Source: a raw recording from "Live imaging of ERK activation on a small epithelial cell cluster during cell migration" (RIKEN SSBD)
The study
The authors model how ERK kinase activity and cell mechanics are coupled in collective epithelial migration. This is one live FRET recording deposited with that work.

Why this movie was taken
To record ERK activity in living MDCK (dog kidney) epithelial cells during migration. The single field holds several separate clusters and part of a larger sheet. The sensor is nuclear, so each spot is a nucleus; cytoplasm and cell borders are unlabelled. Colour is the YFP/CFP ratio on a fixed scale: blue (1.3 or less, low ERK activity), cyan, green (1.85), yellow, red (2.4 or more, high). That YFP is the FRET channel is inferred. Brightness is summed CFP + YFP, mainly sensor amount and focus, not activity; colour in very dim pixels is unreliable. 241 frames, 3 min apart, 0 to 720 min from the start of recording; about 635 x 641 µm at 1.48 µm per pixel (archive value). No drug or stimulus is recorded; medium, substrate and time since plating are unknown. Channels were background-subtracted (inferred) and smoothed; there is no registration or bleach correction, so slow overall colour drift needs caution.

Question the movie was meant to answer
How, if at all, does ERK activity vary over time and position within the clusters and sheet, and how do the cells move meanwhile?

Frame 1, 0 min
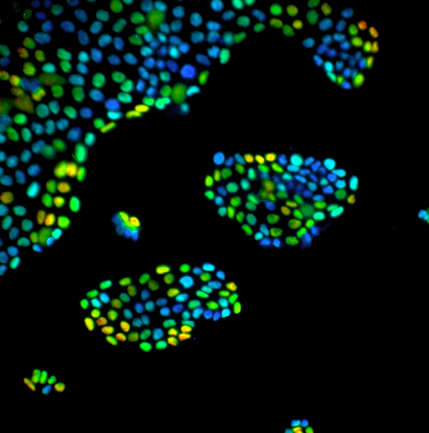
These are MDCK kidney epithelial cells, which hold together through cell-cell junctions, pull on the substrate and crawl as groups. Each carries a nuclear FRET sensor whose ratio reports the local balance of ERK and opposing phosphatases. In migrating MDCK sheets, other work shows that stretch and EGFR-ligand signalling activate ERK, ERK promotes actomyosin contraction, and that contraction pulls on the next cell. This loop can carry ERK waves inward from a free edge while cells move outward. The recording can test whether such coupling appears in islands of different sizes and in a sheet with an open margin.

At the start, ERK activity is already patchy. Several margin stretches are high: the outer rim of the lobe joined to the sheet, one flank of the lower large island, and a group of cells in the first few rows behind the sheet's concave edge. Other margin cells are low, so a free edge alone does not set activity. Closely packed nuclei in the lobe's core and in one half of the upper island are mostly low, consistent with crowding restraining ERK, though this is only a correlation. Even the small clusters mix high and low neighbours. One frame cannot show whether these patches are travelling waves, independent pulses or stable differences.

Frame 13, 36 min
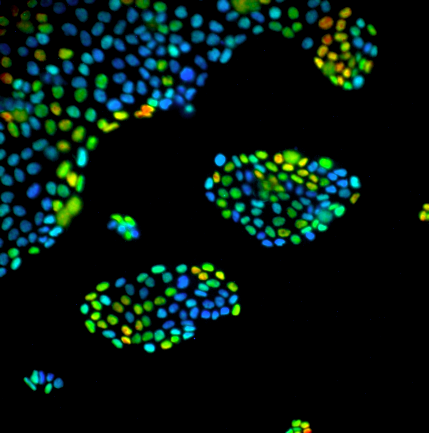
ERK activity crosses the lobe as a wave. At 0 min it was high in the outer rim. It then spread through the low core and reached the neck joining the sheet by about 30 min, while several rim cells fell. That is about 2 µm/min, a rate typical of MDCK ERK waves. The nuclei shift far less than this, so activation passes from cell to cell, probably by EGFR-ligand release, stretch or both. The core lit up while still crowded, so my crowding explanation was too simple.

Elsewhere, ERK activity rises and falls locally. The lower-left cluster and the lower island's flank decline, the right-edge and bottom clusters rise, and elongated cells at the sheet's concave margin peak near 30 min. These opposite changes argue against bleaching or drift. Island outlines barely advance.

Large diffuse signals appear at the concave margin and atop the upper island, probably dividing cells releasing sensor from dissolved nuclei; their ratio may partly reflect mitotic kinases.

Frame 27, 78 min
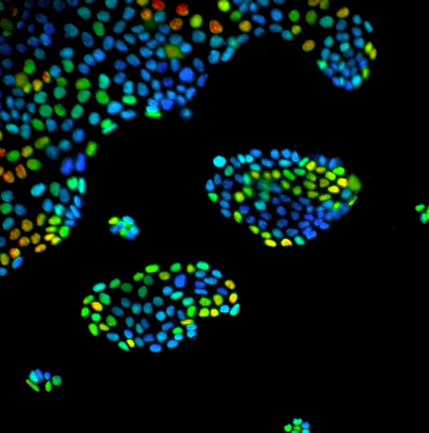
ERK waves now run inward from the sheet's concave margin. Two bands travel at roughly 2 µm/min: activity that lay just behind the margin at 36 min is now several cells deeper, and a second band, strongest at the margin's lower part around 51-57 min, has since spread inward. Cells left behind fall to low activity. This fits relay between neighbours, not cells carrying activity inward.

The second band arose beside the two diffuse margin cells, whose signal dropped before small, low-ratio nuclei appeared by about 63 min. That supports division; whether rounding or cytokinesis stretched the neighbours and triggered ERK is a guess.

The lobe has returned to low activity, while strongly active cells now lie in the adjoining sheet; its wave may have passed through the neck, or another entered from outside. Waves also cross closed islands: in the lower one from one half to the opposite end, in the upper one from the upper margin to the pointed tip.

Both islands and the small cluster near the sheet are also turning counterclockwise, by about 3° and 20° here. Island movement is therefore rotation more than spreading.

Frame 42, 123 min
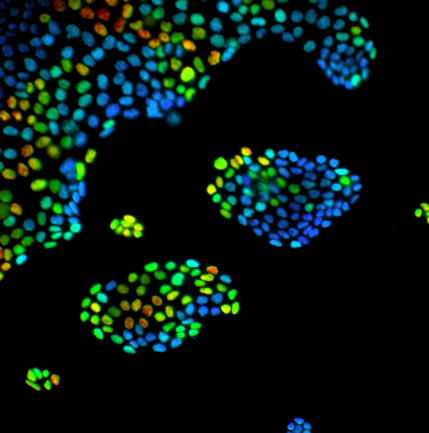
ERK activity now fills the lower island from two sides. Cells beside its indentation and at that end fire first, at about 84-96 min, while cells at the opposite end fire at about 84-102 min. The interior is recruited from both directions, its central cells last at about 111-120 min, so by 123 min the strongest activity sits there and many initiators beside the indentation are low. Each front covers about 2-2.5 µm/min past nuclei that shift far less. Cells switch off behind the front on the indentation side, probably by negative feedback.

The small cluster near the sheet ignites from one side, almost fully between 102 and 123 min, while the bottom cluster goes quiet. Shared medium therefore does not set the timing; contact or short-range ligand is likelier. The upper island quiets along one half as margin cells at its other end rise.

In the sheet, activity moves deeper from the neck but also reaches margin cells, so waves are not only inward. Behind the concave margin, one nucleus breaks into fragments from about 90 min, amid strongly active neighbours. In other epithelia dying cells trigger such responses, but here neighbours were already rising.

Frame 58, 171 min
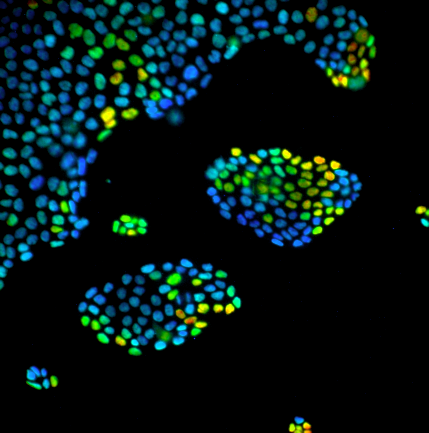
ERK activity now relays through the upper island: the margin cells that were rising at one end pass it along the edge and into the interior. The front crosses roughly half the island at about 2-2.5 µm/min along the margin, clockwise, and the first margin cells switch off behind it. A second focus lights on the lower margin from about 147 min, ahead of the front. The nuclei move the other way: margin cells shift counterclockwise by only about 3 µm here, so activity passes through cells rather than travelling with them.

In the lower island, interior cells shut down over about 40 min, while cells beside the indentation, low at 123 min, rise again from about 147 min. Cells there fired near 93 min, so refractoriness probably lasts around an hour or less. A cell with diffuse sensor beside them resolves into two thin, parallel low-ratio chromatin masses, confirming division.

The lobe's rim reactivates after two such diffuse cells appear there, but a similar cell on the upper island has neighbours that are falling, so mitosis is not a sufficient trigger.

Most sheet activity fades; its remaining band shifts toward the concave margin, so waves also run outward. The bottom cluster ignites from one side as the lower-left one quiets, again arguing against a shared cue.

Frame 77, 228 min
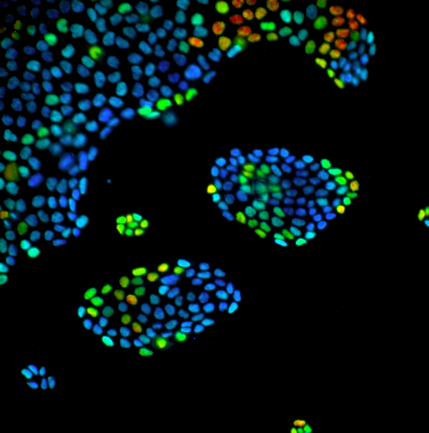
ERK activity leaves the lobe's tip and appears strongly at its neck, while a second front spreads into the sheet from a few cells behind the neck that fire around 189-198 min. This front runs along the concave margin at roughly 3 µm/min. By 228 min its early firers have dropped, leaving a low gap between two active zones. That fits relay followed by negative feedback; whether the lobe's wave seeded this focus is unclear. The band left at the concave corner meanwhile creeps along the margin toward it, at about 2 µm/min.

In the upper island, the wave sweeps on to the lower margin and the pointed tip, which was low at 171 min, while its earlier territory switches off. In the lower island, activity passes around one end, up the opposite margin and into the adjoining interior. Both fronts circle clockwise, and margins are routes as well as sources.

The small cluster near the sheet stays active on average, though individual cells dip near 180-190 min and refire, while the lower-left one falls silent. Its activity is therefore out-of-step pulsing, not one sustained state. It also rotates by about 35°. A probably mitotic cell deep in the sheet leaves its neighbours low, again showing that division alone is insufficient. Outlines barely advance.

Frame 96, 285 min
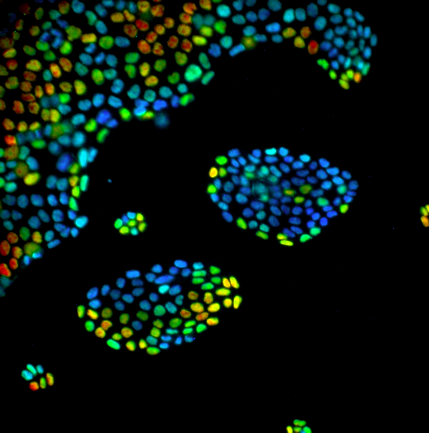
ERK activity floods much of the sheet from at least two directions: the band behind the neck moves deeper at roughly 2.5 µm/min, while a second zone rises at the opposite side of the view. The upper island falls mostly quiet meanwhile, so this is not drift.

At the concave margin, one cell fires near 246 min and relays ERK along the edge at about 2-3 µm/min while cells a few rows behind stay low. The first firers fade within about 40 min. The lobe's wave reverses, ending at its tip. In the lower island, activity rounds one end and re-enters the interior, while the island itself turns about 3° in the opposite sense.

Two lower-island margin cells release sensor by 237 min and leave about four small, low-ratio nuclei, evidently daughters, amid active neighbours. Newly divided cells probably cannot yet join the wave.

In the small cluster near the sheet, cells drop out around 237-258 min and some later recover, now enough of them together to lower the whole group. The lower-left cluster reignites from one cell.

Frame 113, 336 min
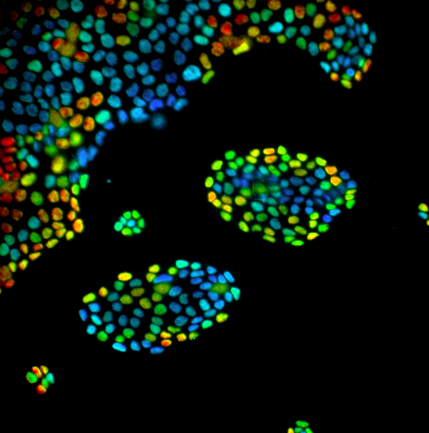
Two ERK waves collide in the lower island. Active zones at opposite ends spread inward, meet in the interior around 312-318 min, and much of the centre is low by 336 min. Neither wave clearly passes through the other, as expected if each leaves refractory cells behind. Activity persists in cells toward the previously quiet upper-left margin, while cells beside the indentation fire again.

In the upper island, ERK relays from one end along both margins toward the tip at roughly 3-4 µm/min, leaving much of the crowded core low. Two cells near the tip become diffuse at about 297 and 303 min, and previously low neighbours fire at 312-318 min, before the margin fronts arrive; rounding may have deformed them. Both then drop and leave thin, low-ratio daughter chromatin by about 336 min.

A focus in the neck sends activity both along the concave margin at nearly 3 µm/min and into the lobe's rim, as its first firers fade. The sheet's earlier flood recedes, except where a band travels outward to its lower margin.

Two lower-island nuclei become diffuse by 318 min, probably entering mitosis, yet many neighbours stay low or fall. Outlines barely advance.

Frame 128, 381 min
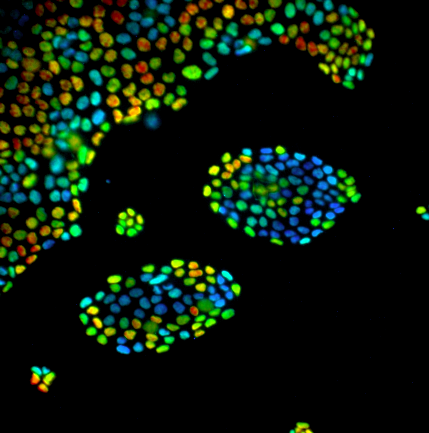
Two ERK fronts now converge along the sheet's concave margin. From the active cells toward its lower end, activation advances through the low stretch at roughly 2.5-3 µm/min, while cells on the neck side fire from about 342 min. The last low cells between them have risen by 381 min. The deeper sheet also fills in, while early firers in the neck and in the old deep band shut off. Activity also spreads from the lobe's rim into its core by 351 min.

In the lower island, ERK relays along the upper margin at about 2.5 µm/min while most of the centre stays low, so the margin again carries the wave. Its two diffuse cells divide, leaving thin, low-ratio daughter chromatin by 360 min. A flattened neighbour of one fires at about 345 min and a second neighbour by 351 min, perhaps because they were deformed, but cells beside the other stay low.

The upper island mostly quiets, yet some cells at one end dip near 360 min and refire by 372 min, so recovery can be far shorter than an hour.

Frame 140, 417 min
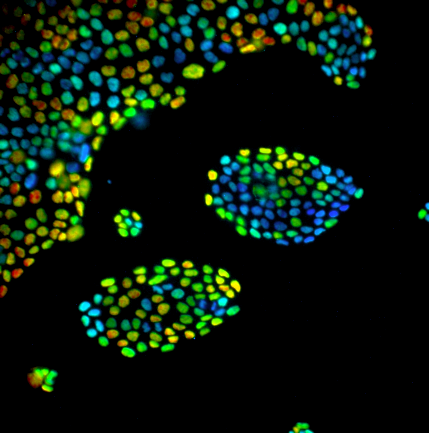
ERK activity now fills the lower island's interior, which had been mostly low since the fronts collided near 312-318 min. Active margin and lower interior cells recruit the centre at about 399-417 min, while cells at the left end switch off. The centre could therefore be re-excited after about 80-100 min, though that includes waiting for a new front. Two further diffuse cells have divided; their small daughter nuclei remain low among active neighbours, as after earlier divisions.

In the upper island, activity runs along the upper margin and adjoining interior toward the tip at roughly 2-2.5 µm/min, and the early firers shut down behind it. The lobe quiets almost throughout, and much of the deep sheet falls too.

Behind the concave margin's lower part, a low pocket fires from its lower side at about 2 µm/min. Two margin cells there release their sensor by 405 min, probably entering mitosis, but nearby cells were already active. Outlines still barely advance, so repeated ERK waves are not sufficient for rapid spreading here.

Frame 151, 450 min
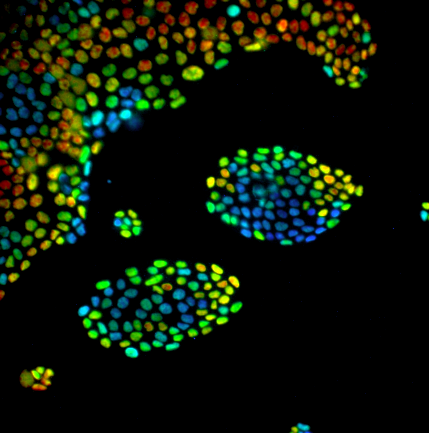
ERK activity floods the lobe from more than one side. Outer-flank cells rise from about 408 min and cells by the neck and upper rim by about 414-420 min; the core is recruited between about 426 and 444 min, and nearly the whole lobe is active at 450 min. A small group at the tip fires separately by about 420-435 min. The crowded nuclei have barely shifted, so this again looks like relay. Much of the adjoining sheet rises too, too broadly to assign to one source. Along part of the concave margin, cells shut off while a group a few rows behind fires.

The two diffuse margin cells divide. Their ratio falls abruptly near 429 min while many neighbours stay high, and paired low-ratio daughters appear by about 432-438 min. A deeper cell ringed by active neighbours behaves similarly. Such a cell-autonomous drop fits loss of mitotic kinase activity at mitotic exit: a widely used nuclear ERK sensor of this kind also responds to CDK1 [PMC8548211]. Diffuse cells' high ratios should therefore not be read purely as ERK.

The upper island's wave reaches the tip at roughly 2.5 µm/min. The lower island's interior switches off while a few cells at its left end fire at 426-441 min and begin to fade. The lower-left cluster rises, partly through one diffuse, probably mitotic cell, while the bottom one falls, again arguing against drift.

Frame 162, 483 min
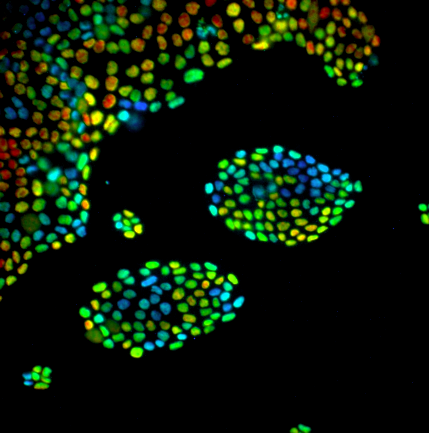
The upper island is re-excited by two fronts. Its tip shuts down as activity continues round onto the adjoining lower side from about 453-459 min, while cells at the opposite end of the lower half fire at about 459-468 min. The two meet in the middle at 477-480 min, so the whole low half lights within 25 min although each front covers only about 1.5-2.5 µm/min.

Mitosis accounts for part of the lower-left cluster's high signal at 450 min. Its diffuse, high-ratio cell falls within about 6 min and becomes two low daughters by about 468 min, while its neighbours stay high until later. That strengthens the case for a cell-autonomous mitotic signal.

In the sheet, ERK activity moves outward to the concave margin. Low cells near its corner fire from the tissue side at 471-483 min, and edge cells further down follow as rows behind them shut off. Deeper low cells also fire, so waves again run both ways. In the lower island, activity shifts from the right margin into the nearby interior, and two left-end cells become diffuse by about 480 min.

A lobe-tip cell, crescent-shaped at 450 min, breaks into low-ratio fragments and leaves the epithelium by about 477 min, probably dying. Its neighbours were already active and fade afterwards. A sheet nucleus also fragments, either abnormal division or death.

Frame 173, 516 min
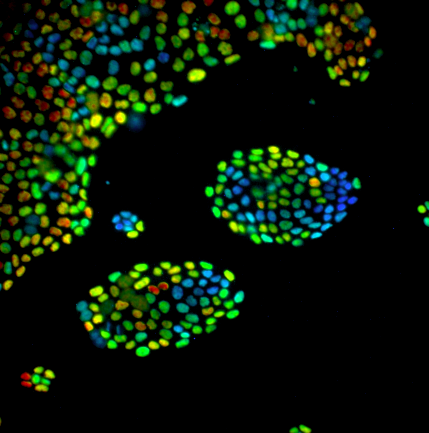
A cluster of divisions builds in the lower island's left half: about seven cells are diffuse at some point in this interval. One at the left margin stays diffuse from about 489 to 510 min, then drops and separates into two bodies by 516 min. Two earlier ones, diffuse since 474-480 min, drop by 501-507 min while many neighbours stay active. Beside the newer mitotic cells, low neighbours fire by 510 min, two strongly; rounding may have deformed them, but the nearby interior is activating too as the right half shuts down.

The neck and lobe divide at the same time. At least five cells there are diffuse and high around 480-510 min, and several drop and split by 507-516 min, so part of the lobe's high signal and of the neck's fall is mitotic rather than ERK. Activity also strengthens in small tip cells by 504-510 min, consistent with some continued relay outward.

In the lower-left cluster, the daughters born near 468 min are low until about 489 min, then among the highest by 504 min. Newborn cells are therefore only briefly silent, for roughly half an hour here.

The upper island's lower half and tip switch off while its upper margin reactivates. The small cluster near the sheet shuts down from one side.

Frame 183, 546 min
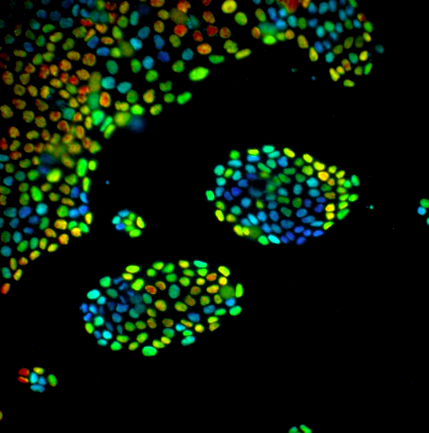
Mitosis separates the two halves of the lower island. In the left half, the diffuse cells lose their high ratio over about 519-546 min and give way to many small, low-ratio nuclei, probably daughters. Some nondividing neighbours fall too, so that quiet end combines mitotic exit with a genuine ERK decline. Meanwhile the low right half fires from its upper margin and centre at very roughly 2-3 µm/min. A diffuse cell appears there only around 537 min, too late to start it.

In the upper island, ERK passes from the upper margin to the low tip and rounds it within 15 min of about 531 min, faster than earlier fronts. Near-simultaneous recovery probably contributes, since a few tip cells fire before the front reaches them. The first-active margin shuts down.

The small cluster near the sheet reignites from its still-active side, so its shutdown was partial. In the lower-left cluster, the two highest cells, probably the recent daughters, stay high while several neighbours fall and have not refired by 546 min, so relay from an active cell is not immediate. The lobe's core switches off, partly because daughters of its recent divisions are low, while the sheet's deep active zone spreads into adjoining low cells.

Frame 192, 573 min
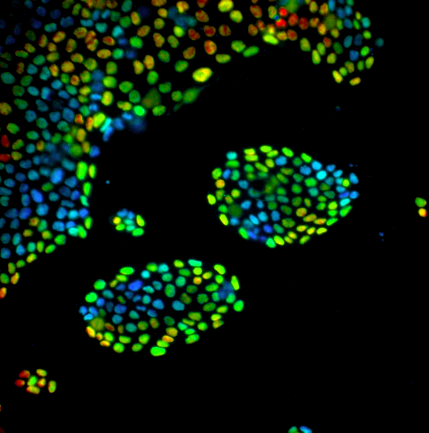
ERK activity circles the upper island clockwise. Cells just past the tip recruit the low lower margin at roughly 3 µm/min, while the tip shuts down behind them. The opposite end rises separately, ahead of that front's arrival. The island's margin nuclei move the other way, about 4 µm counterclockwise in 27 min, so the cells turn slowly against the wave. Part of the low patch at the far end is daughters of a margin cell that was diffuse until about 552 min.

Much of the sheet behind the lower concave margin switches off, leaving a thinner active rim, while neck cells peak and low cells at the lobe's base begin to fire. In the lower-left cluster, the low cells beside the two highest fire by about 564-570 min, consistent with delayed relay or recovery.

A flattened concave-margin cell enters probable mitosis. Sensor fills its spindle-shaped body by 555 min, and the cell then shortens by 573 min, probably rounding with thin adhesions left behind. In the lower island, the right-hand diffuse cell drops abruptly by 570 min while its neighbours stay active, again fitting mitotic exit. At the lower left, margin cells rise before a nearby diffuse cell appears, so its mitosis did not start them.

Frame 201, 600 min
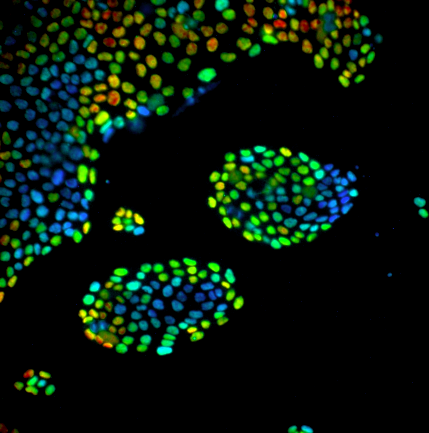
ERK activity completes its circuit of the upper island's lower margin. The low cells at its far end fire by 600 min, reached from both sides, while those near the tip that were active at 573 min shut down. Another front moves from the neck through the lobe's low base and core, leaving mainly the far rim low.

In the lower island, the right interior switches off within about 20 min, but the margin there stays more active. Low cells at the left end fire at 582-591 min beside the diffuse cell. That cell drops abruptly by 588-591 min and then divides as its neighbours stay high, so mitotic deformation may have helped recruit them, although the adjoining margin was already active.

The spindle-shaped concave-margin cell also drops by 588 min and leaves small low nuclei along a still-elongated body. It therefore probably divided without rounding fully, contrary to my guess.

The small cluster near the sheet refires its low side within about 15 min as the lower-left and right-edge clusters decline, again separately timed.

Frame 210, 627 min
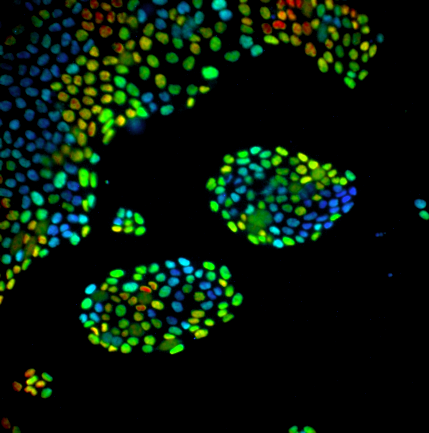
ERK activity relays from the lower island's left end into its low interior at roughly 2 µm/min, while several left-margin cells shut off behind it. Interior cells are already rising when three of them enter probable mitosis at about 603-612 min, so those divisions did not start the front. Two cells beside the central one become exceptionally active by 618-624 min, though, so rounding may amplify ERK locally. The older mitotic cell at the lower left drops abruptly and splits by 627 min.

The spindle-shaped cell at the concave margin clearly divided: its two separated daughters, low until about 612 min, are compact and active by 627 min, again after roughly half an hour.

Behind that margin, the active band moves deeper at about 2.5 µm/min, recruiting low cells as much of the neck-side tissue fades. In the upper island, ERK runs along the upper margin to the tip while the tip's lower side stays low and the opposite end quiets. A very large diffuse body, either one giant mitotic cell or overlapping ones, fills part of the lower half from about 609 min and stays high. The lower-left cluster rises as the small one near the sheet falls, which argues against drift.

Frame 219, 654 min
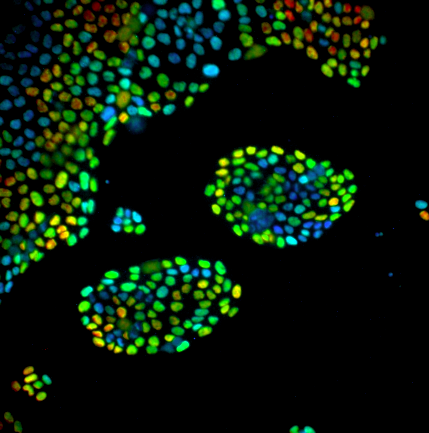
ERK activity closes the gap in the lower island. Its low right-hand interior fires between about 630 and 645 min, recruited from the active left interior and from the right and lower margins, while a low pocket under the upper margin persists. The left interior meanwhile quiets, partly because mitotic cells lose their high ratio one after another by 654 min, as does one on the lower margin. The two exceptionally active cells beside the central mitotic cell fade as it exits, around 636-642 min. That fits rounding amplifying ERK locally, although the wave's normal shutdown would look the same.

In the upper island, the front rounds the tip: low cells there fire by about 642-648 min, while the lower margin behind the tip stays low. The very large diffuse body drops to a low ratio between about 639 and 651 min beside neighbours that stay active, so it too was probably mitotic.

The sheet's band moves deeper, and its low pocket near the lower concave margin fires, while neck-side tissue quiets. Where the neck meets the lobe, a flattened edge cell fills with sensor by 645-648 min, probably entering mitosis, and is still spindle-shaped at 654 min. The small cluster near the sheet falls as a right-edge cell rises.

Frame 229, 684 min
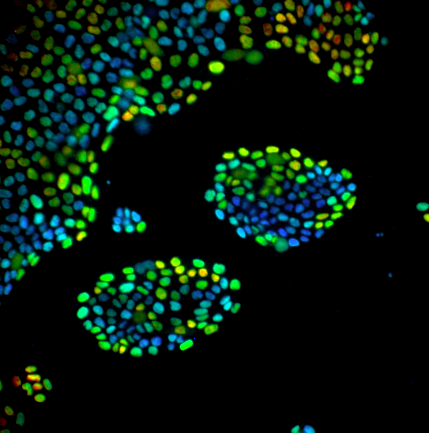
ERK activity fills the low pocket under the lower island's upper margin as a relay. Cells there fire one after another toward the right end between about 663 and 678 min, at roughly 3 µm/min, while the left-hand lower margin and most of the interior shut down. A diffuse cell on the upper margin stays high beside them, then drops by 684 min as its neighbours remain active, again fitting mitotic exit.

In the sheet, activity moves outward above its lower margin: edge cells rise from about 663 min as the rows behind them go low. The deeper band largely fades, with some dim cells farther in rising.

In the upper island, the tip and right interior turn low, while a small group on the lower side just past the tip stays active; its leading edge moves little after about 675 min. The large mitotic body leaves a cluster of several small, low-ratio nuclei by about 663-669 min, which adds to the quiet lower half.

The spindle-shaped neck cell rounds by about 663-675 min, while a neighbour turns diffuse by 681 min. The small cluster near the sheet is silent except for one edge cell. Cells of another group crawl in at the corner beside the lower-left cluster, at roughly 0.3 µm/min, more than twice the usual nuclear speed here.

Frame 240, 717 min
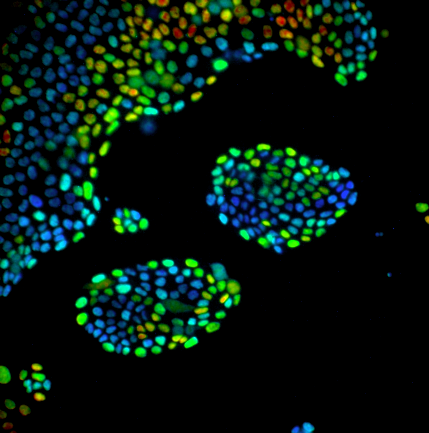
ERK activity reignites across the tissue between the neck and the sheet's concave corner. Low cells behind the margin rise by about 690-702 min, with the neck and corner already active, so two sources may contribute. The lobe's tip and much of the deeper sheet shut down. The two diffuse neck cells drop in turn, around 687-690 and 705-711 min, leaving low-ratio nuclei amid active neighbours, again fitting mitotic exit; two more cells behind the concave margin become diffuse by 693 min.

In the upper island, after a pause, activity continues clockwise along the lower side at about 2 µm/min, while the tip falls and right interior cells rise. The island's nuclei keep turning counterclockwise, about 3° here.

In the lower island, the pocket under the upper margin shuts off by about 702 min. Two right-end margin cells become diffuse by 690 and 702 min, and adjacent cells then intensify; mitotic deformation may amplify an existing response. Cells beside another diffuse one near the lower margin also fire strongly by 708 min.

The small cluster near the sheet refires from one side as the lower-left one declines, so local excitation and recovery persist after nearly twelve hours.

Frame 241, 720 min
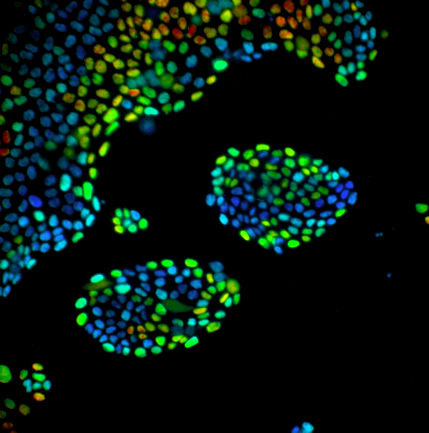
One of the lower island's two mitotic right-end cells exits mitosis and divides: its diffuse sensor separates into two low-ratio bodies within 3 min. The other stays diffuse and high, and nearby nondividing cells remain active, again fitting a cell-autonomous loss of mitotic kinase activity. Diffuse cells behind the sheet's concave margin are also dropping, probably for the same reason.

ERK keeps advancing cell by cell elsewhere. In the small cluster near the sheet, a low cell fires beside already active neighbours, extending its recovery. On the upper island's lower side, cells ahead of and within the active stretch intensify, as does a low cell on the sheet's concave margin. One frame interval is too short to give speeds.

Nuclei barely move in 3 min, but over twelve hours the two islands have turned counterclockwise by about 60-80° and the small cluster by about 280°. ERK activity recurs as local pulses and relayed waves, inward, outward and along margins; round the two islands its prevailing sense is clockwise, against the rotation. Parts of the sheet's edge have crept forward by 20-35 µm. Without tension or ligand measurements, the movie cannot say what relays ERK or whether the waves drive the turning.

